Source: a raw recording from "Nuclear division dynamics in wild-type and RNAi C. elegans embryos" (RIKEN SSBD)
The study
A collection of 3D time-lapse recordings of early C. elegans embryos, either wild type (N2) or with one gene silenced by RNAi, made to measure nuclear division dynamics. This is one recording of many and was not chosen for what it shows, so it may be uneventful.

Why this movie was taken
It records one embryo after RNAi of Y43F4B.6 (the gene also named klp-19, a kinesin-like protein; this name is not in the record). The imaging is label-free DIC, so there is no fluorescent marker and grey levels show optical relief, not the amount of any molecule. The six panels are six focal planes of the same embryo, 3.5 µm apart, in reading order; a nucleus can pass from one panel to the next. There are 180 frames, 40 s apart, from 0 to 119.3 min; time since fertilisation is not recorded. Scale is given as 0.158 µm per pixel. Anterior is not marked. Each frame was shrunk and divided by its median brightness, so overall brightness changes over time cannot be read. Twenty-seven frames are missing and appear black; this is not biology.

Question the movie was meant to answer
When, where and how do nuclei divide in an early embryo with Y43F4B.6 silenced?

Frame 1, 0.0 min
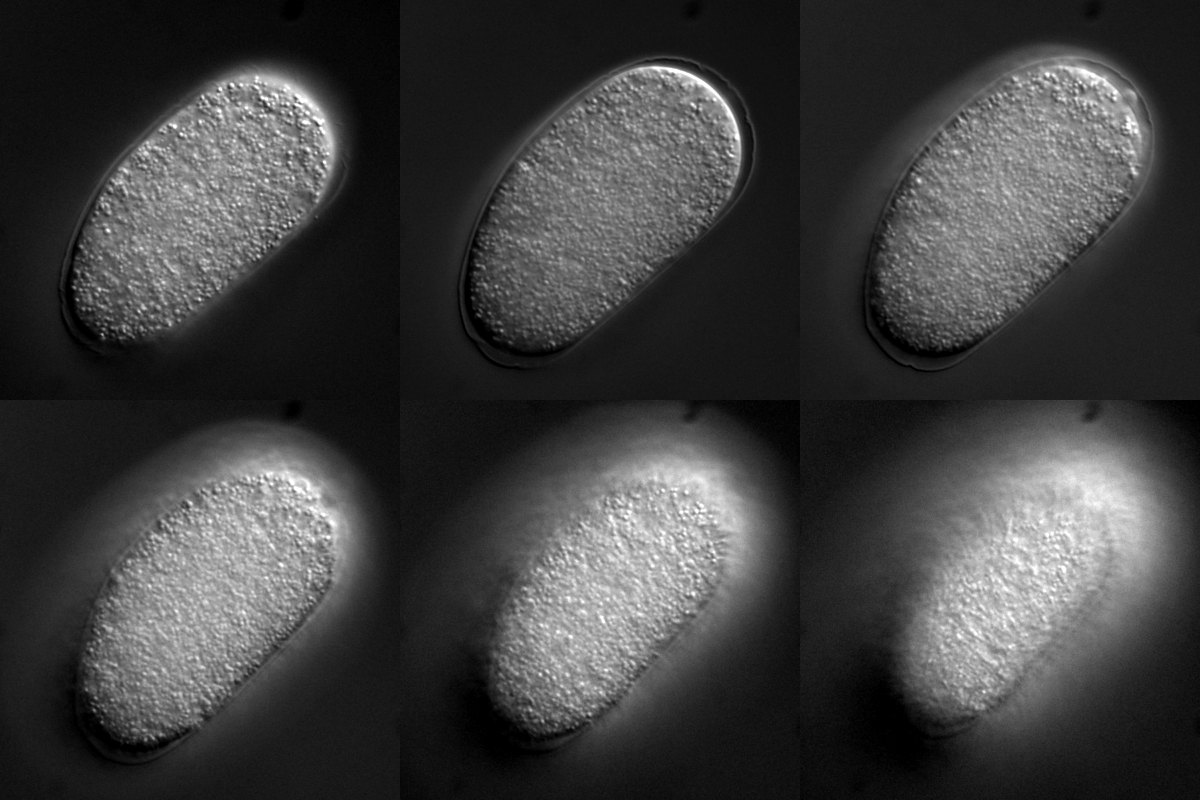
This is a one-cell *C. elegans* embryo inside its eggshell: a single continuous cytoplasm packed with yolk and lipid granules, with no furrow or internal cell boundary in any of the six planes. DIC shows nuclei only indirectly, as smooth discs where the nuclear envelope excludes granules. Normally, the fertilised oocyte completes two meiotic divisions, extruding polar bodies usually at the future anterior; oocyte and sperm pronuclei then form, meet and enter mitosis. Sperm-derived centrosomes organise the spindle, and cortical pulling displaces it posteriorly, giving a larger AB and a smaller P1 cell.

RNAi of klp-19 tests a chromosome-associated kinesin-4. In other work, KLP-19 helps push chromosomes away from spindle poles; its loss leaves them poorly aligned and stretched or lagging at anaphase. Such errors could appear here as misshapen or multiple nuclei, although chromosomes themselves are hard to see in DIC.

No distinct pronucleus interrupts the granules now, and the cortex is smooth, drawn back from the eggshell at both ends. The embryo is therefore probably in or just past meiosis, before pronuclei enlarge. A small smooth patch near one pole might be meiotic material or a young pronucleus, but one frame cannot establish this or the anterior end.

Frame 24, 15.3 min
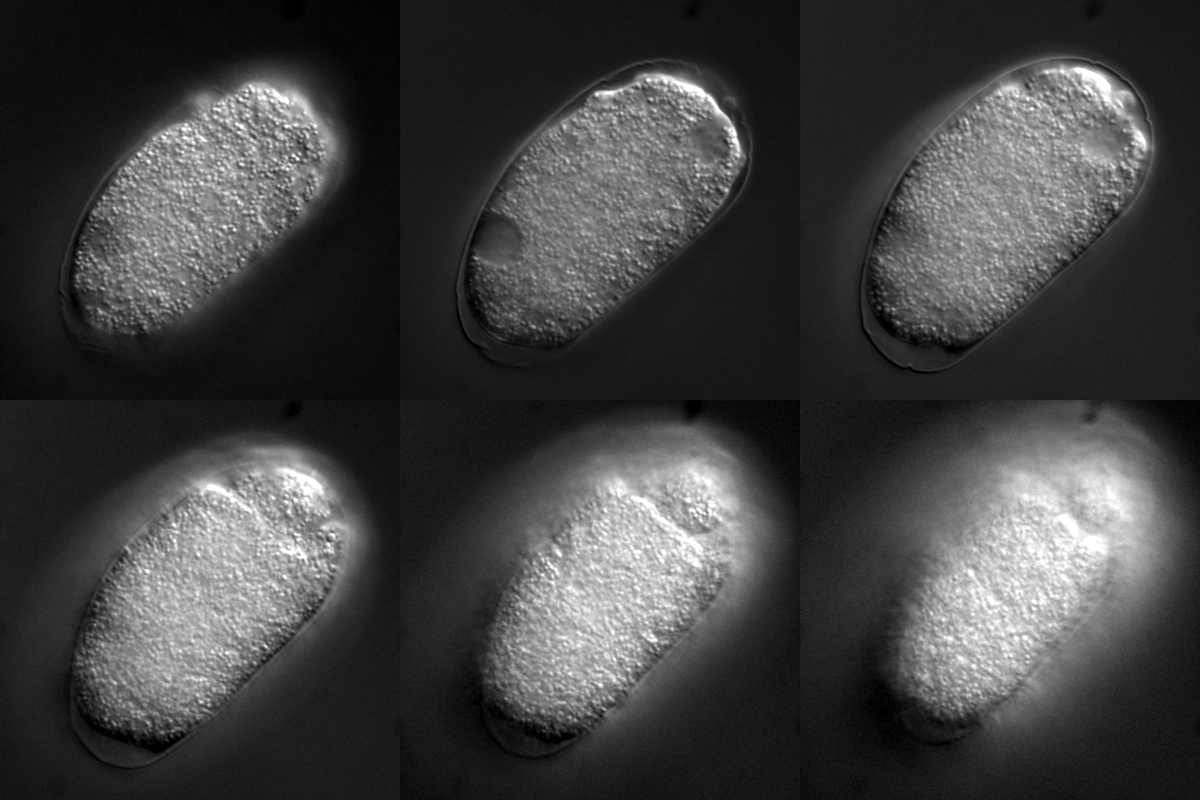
The zygote has left meiosis and begun polarising while its two pronuclei swell. Fine granules still filled the cytoplasm evenly at 5 min. A faint clearing then appeared toward one end, and by 12.7 min a smooth disc lay against the lateral cortex there, larger and sharper by 15.3 min as nuclear import probably expanded it. A second, less distinct clearing sits close to the opposite pole, probably the oocyte pronucleus.

The cortex at that opposite pole folds from about 9 min, and in the deeper planes a furrow now sets off a granule-filled lobe. In wild-type zygotes, sperm centrosomes trigger actomyosin flow away from the posterior, so the anterior ruffles while the posterior smooths. The ruffled end is therefore probably anterior, and the large disc the sperm pronucleus. The furrow lies nearer the pole than a typical mid-embryo pseudocleavage furrow; it may be strong ruffling, or an abnormal contraction, which cannot yet be tied to klp-19 loss. The pronuclei have not met.

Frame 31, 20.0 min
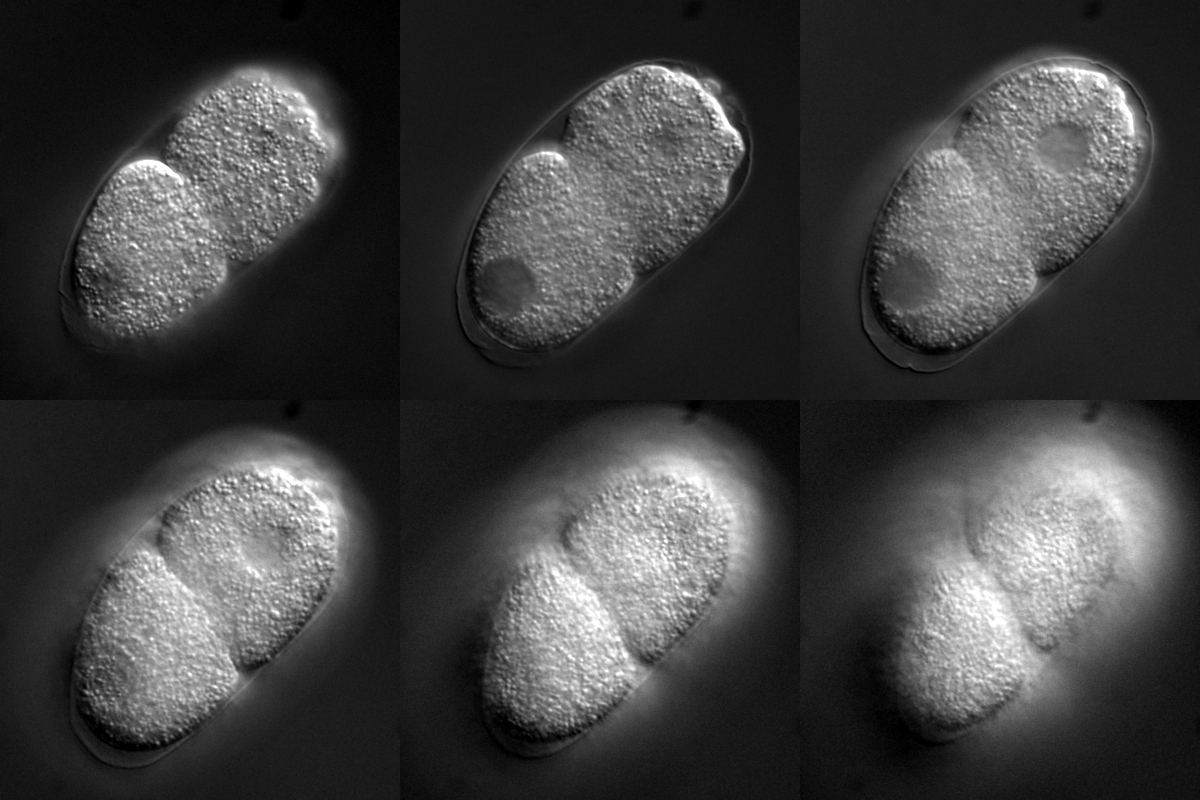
The zygote is now at pseudocleavage, and its pronuclei have begun to move together. The cortex starts to pinch on one flank near mid-embryo at about 16 min, is deeply indented there by 18.7 min, and by 20 min has folded in on the opposite flank too. This is not cytokinesis: granular cytoplasm still runs through the neck in the middle planes, and no mitosis has occurred. The furrow probably marks where anterior-directed actomyosin flow leaves a contractile anterior cortex beside a relaxed posterior one. The earlier polar lobe shrinks by 16.7 min and is gone by 18.7 min, so it was probably transient ruffling rather than a lasting defect.

Both pronuclei have enlarged and become sharply round. The presumed oocyte pronucleus has left the anterior cortex and moved inward, probably carried by dynein along sperm-aster microtubules. The sperm pronucleus has come off the lateral cortex and shifted toward the posterior pole. Each looks single, so meiosis has left no obvious extra nuclei.

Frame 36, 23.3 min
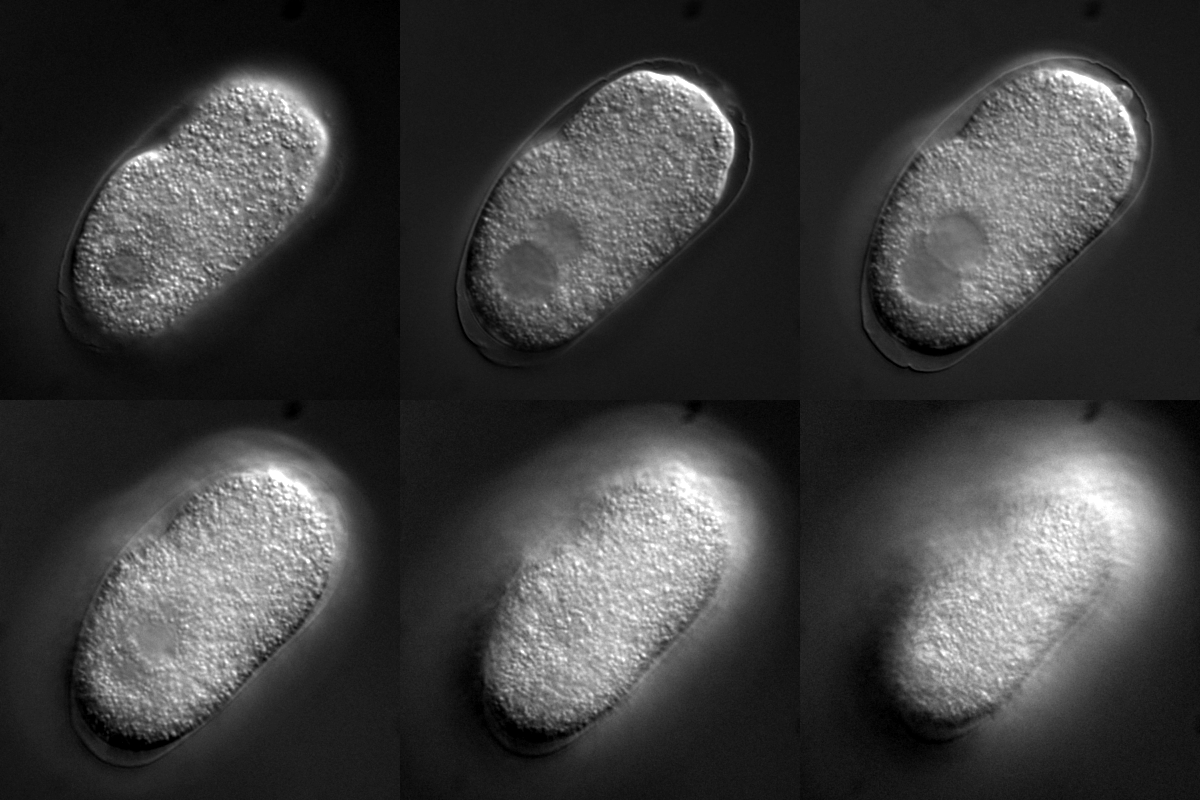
The oocyte pronucleus has crossed the zygote and met the sperm pronucleus in the posterior half. It creeps about 3 µm between 20 and 21.3 min, then covers roughly 15 µm by 22.7 min (about 11 µm per minute), and by 23.3 min the two lie against each other. This slow-then-fast run fits other work, in which dynein on the oocyte pronuclear envelope walks along sperm-aster microtubules toward the centrosomes; the asters cannot be resolved here. The sperm pronucleus moves inward much less, about 5 µm, perhaps the start of centration. Meeting at this end strengthens the earlier anterior–posterior assignment.

Meanwhile the pseudocleavage furrow relaxes, first on one flank, leaving a shallow notch on the other, and the anterior cortex smooths. Cortical contractility is therefore probably falling, as expected before mitosis.

Both envelopes still exclude granules, so the nuclei have not broken down. Pronuclear migration looks normal, which is unsurprising: KLP-19's main known mitotic role comes later, on the chromosomes and spindle.

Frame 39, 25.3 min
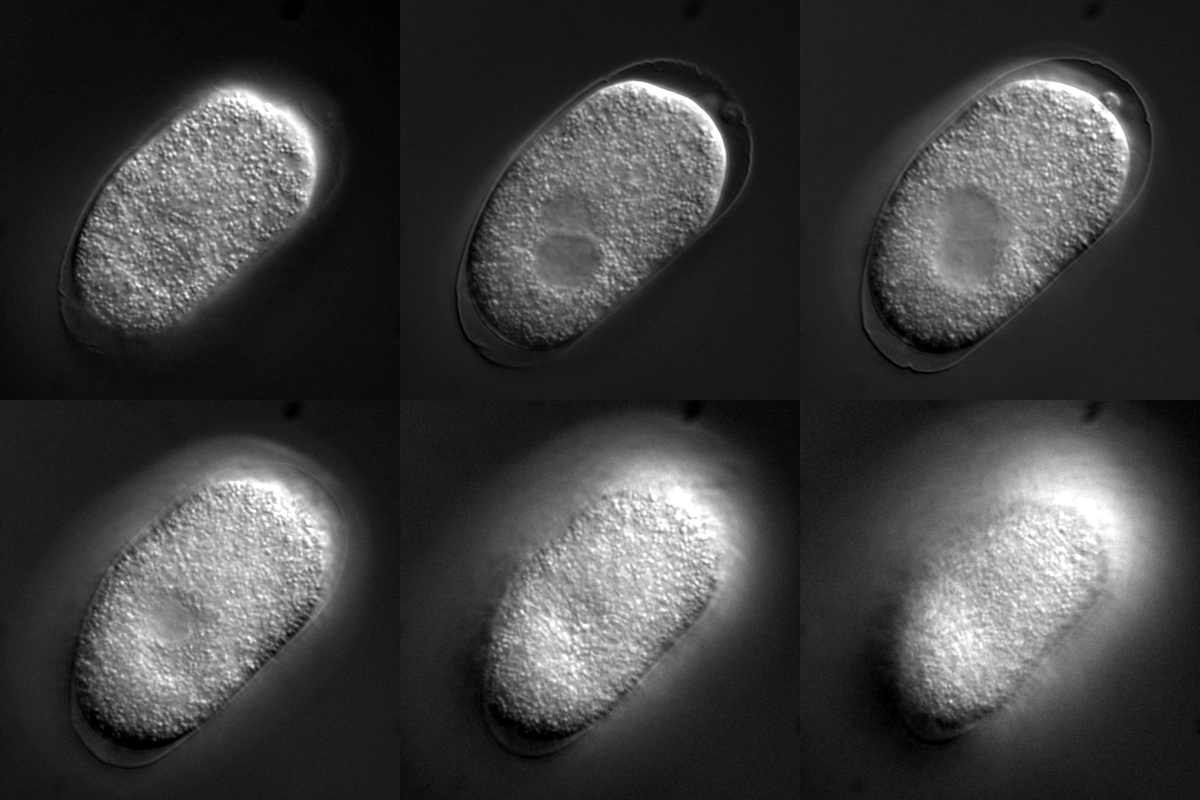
The joined pronuclei are now centring and rotating as a unit, which positions the zygote's first spindle. The pair hardly advances up to 24.0 min, though it has already begun to turn, and then shifts about 5 µm toward mid-embryo by 25.3 min. It also moves inward in depth: the sperm pronucleus leaves the uppermost plane. The line joining the pronuclei starts almost parallel to the long axis and turns by roughly 45°.

In other work, the two centrosomes sit at the ends of the seam between the pronuclei, so this turn swings them toward the anterior–posterior axis. Dynein pulling on astral microtubules probably drives both movements, though neither centrosomes nor asters are resolved here. Rotation is still incomplete.

Both pronuclei remain granule-free with a distinct flat boundary between them, so nuclear breakdown is not yet evident. The pseudocleavage furrow has disappeared and the cortex is smooth. A small body beside the retracted anterior cortex is probably a polar body, supporting the axis assignment.

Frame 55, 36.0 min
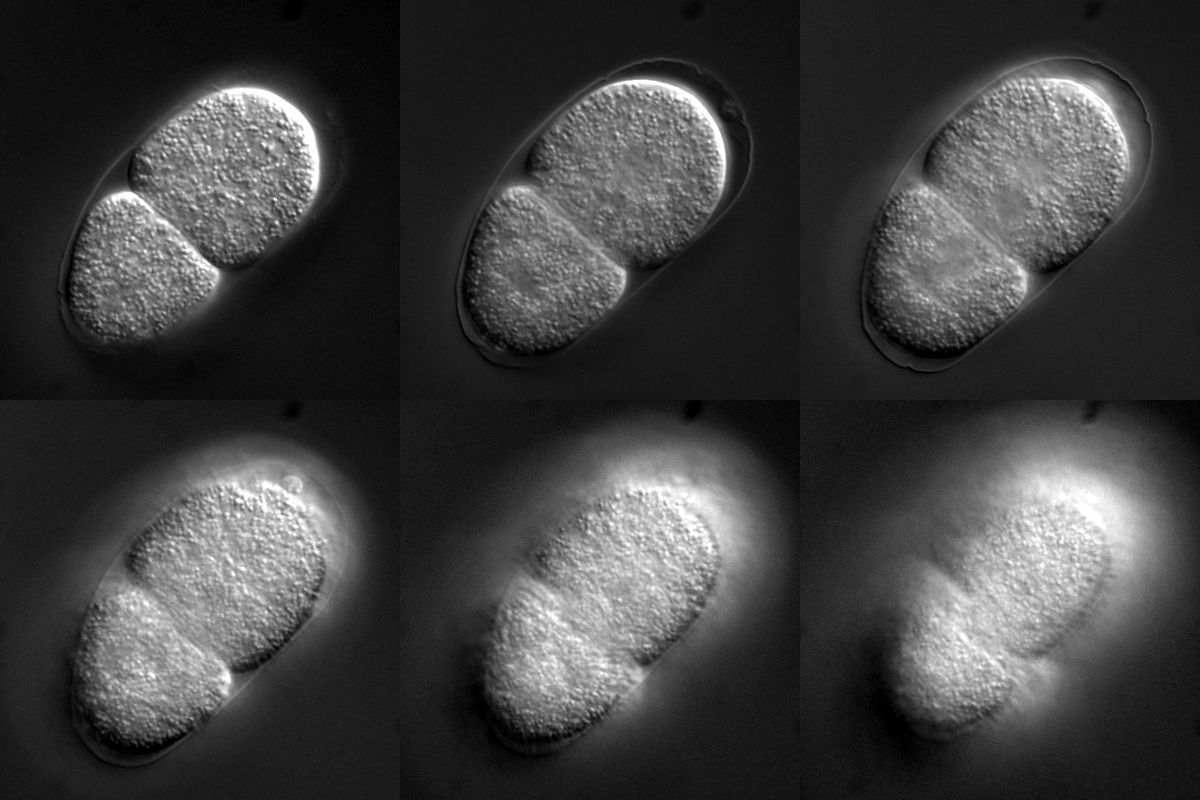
The zygote has completed its first mitosis and divided unequally into a larger anterior AB and a smaller posterior P1. The joined pronuclei reach the embryo's middle by 27.3 min. Their discs then blur at 28.7 min and are lost by 30.7 min, leaving only a small smooth central patch, as expected when the envelopes break down and a spindle replaces them. By 32.0–32.7 min a clearing lies in the posterior half, probably around a spindle pole.

Cytokinesis is quick: at 32.7 min a furrow is barely hinted at in the deeper planes, at 33.3 min both flanks are notched, by 34.0 min they are deeply cut while the anterior cortex bulges, and a boundary separates the cells by about 35 min. Its posterior offset suggests that cortical pulling on the spindle still works.

Neither daughter has a sharp round nucleus yet. P1 holds an irregular clearing, and AB has diffuse ones, including one near the new boundary, where the AB nucleus also re-forms in wild type. These could be asters, re-forming nuclei or lagging chromatin; a klp-19 segregation defect is not yet shown.

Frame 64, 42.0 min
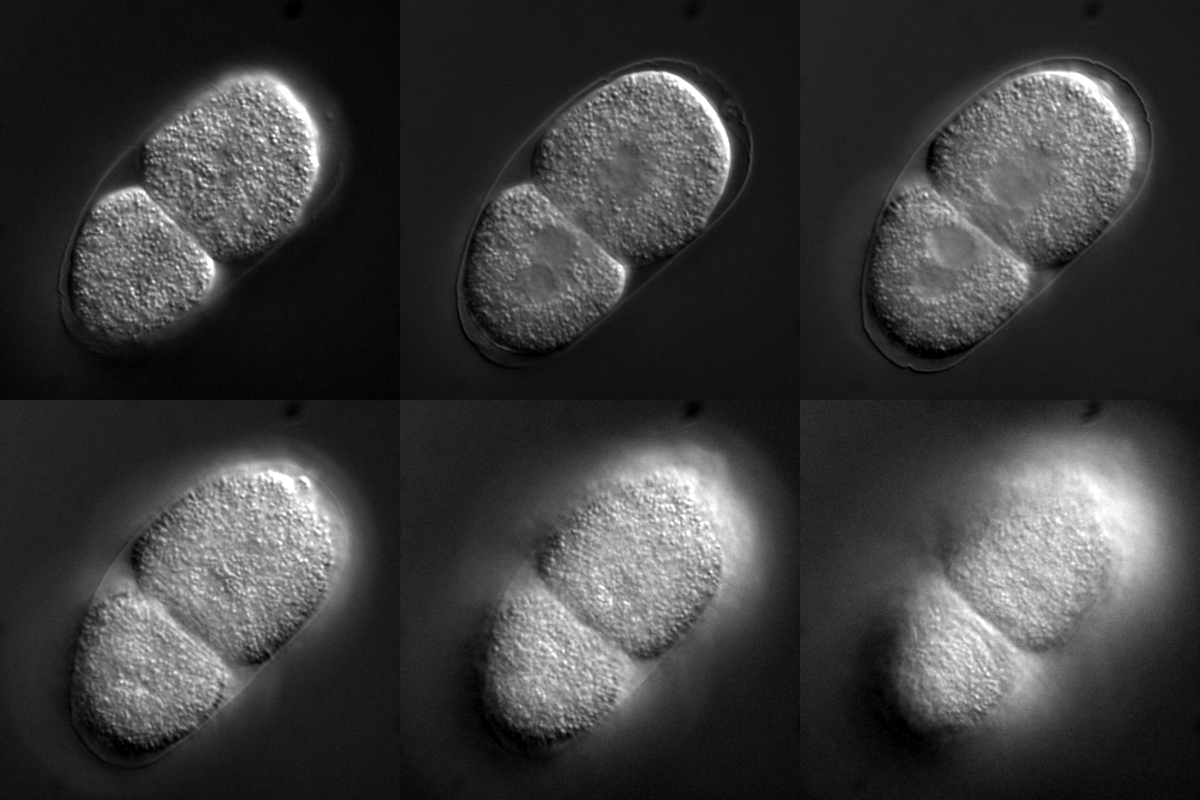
The two daughters are rebuilding their nuclei, but not as single round discs. In AB a small smooth disc appears on the side facing P1 at 37.3 min, with a second, smaller one beside it in the plane above by 38.0 min. The clearing widens to a broad, lobed nucleus by 42.0 min, probably through nuclear import. It still excludes granules, so AB is probably in interphase rather than entering mitosis.

P1 holds two smooth discs instead of one. By 40.7–42.0 min a sharp disc lies almost against the AB boundary and a second sits directly behind it, with a narrow band between them. Both persist in the same planes and sharpen together, so the second is unlikely to be just a centrosome region. In wild-type embryos recorded the same way, each daughter has one round nucleus by this stage.

Two nuclei in one cell suggest that chromosomes arrived in separate masses, each wrapped in its own envelope. KLP-19 depletion leaves multiple lagging chromosomes in other work (PMC10634869), so a segregation error is a plausible cause. Failure of the maternal and paternal chromosomes to merge, the 'paired nuclei' phenotype (PMC7544505), is an alternative. Chromosomes are unresolved, so the movie cannot separate these.

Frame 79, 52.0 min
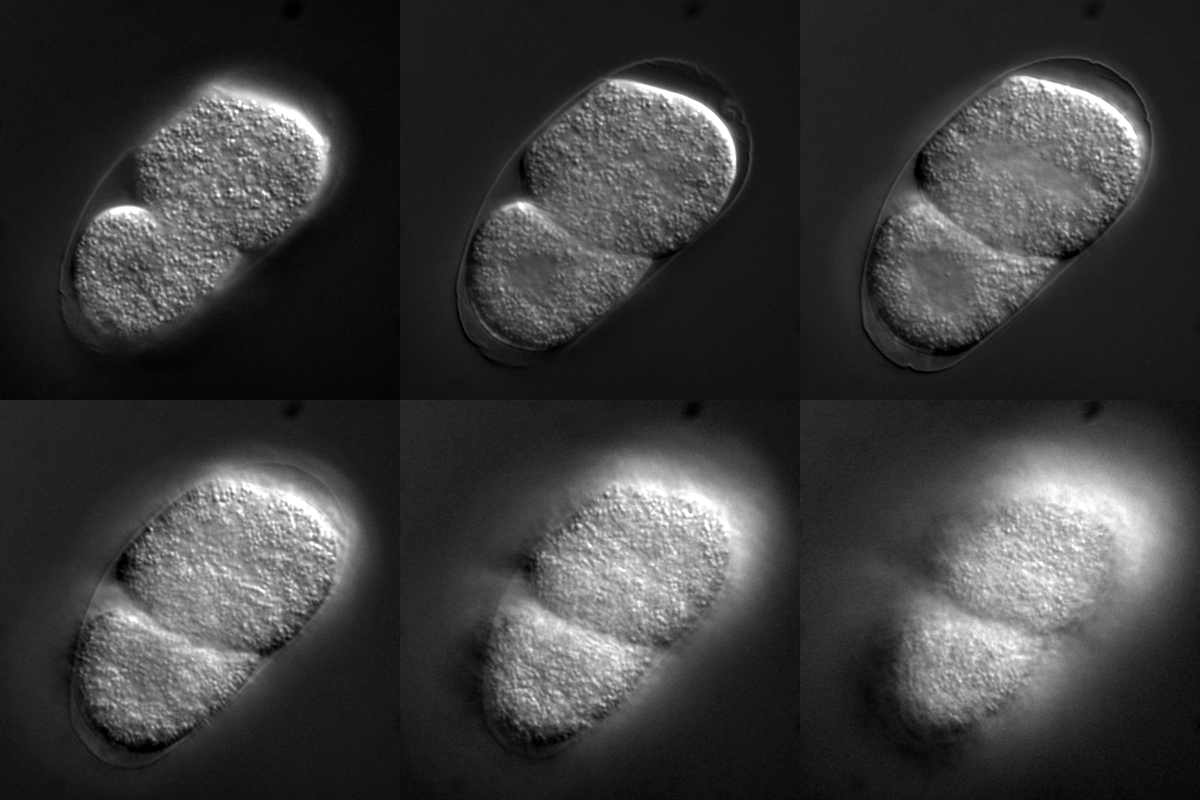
AB has gone through prophase and is now probably in anaphase, while P1 lags behind, the usual wild-type order. AB's nucleus moves away from P1 to the cell centre and becomes one large, granule-free disc by 45.3–46.7 min. The disc softens at 48.7 min and gives way to a diffuse clearing by 50.7 min, when the envelope has probably broken down. By 52.0 min AB has abruptly stretched obliquely to the embryo's long axis around an elongated clearing, probably the spindle, and its boundary with P1 has tilted and bent. In wild type, the AB spindle forms crosswise and skews as it lengthens within the eggshell. No furrow is evident yet.

P1's two discs leave the AB boundary together and press against each other. At 46.0–47.3 min their centres lie about 6 µm apart, with a thin straight boundary between them, much like the paired pronuclei before the first mitosis. P1 therefore carries two nuclei, or one divided by an envelope, unlike the single wild-type nucleus. The dividing line fades at 48.0–48.7 min, leaving one long clearing whose rim blurs by 52.0 min, perhaps at mitotic entry. This fits chromosome missegregation after klp-19 RNAi, but parental genomes kept apart could look the same.

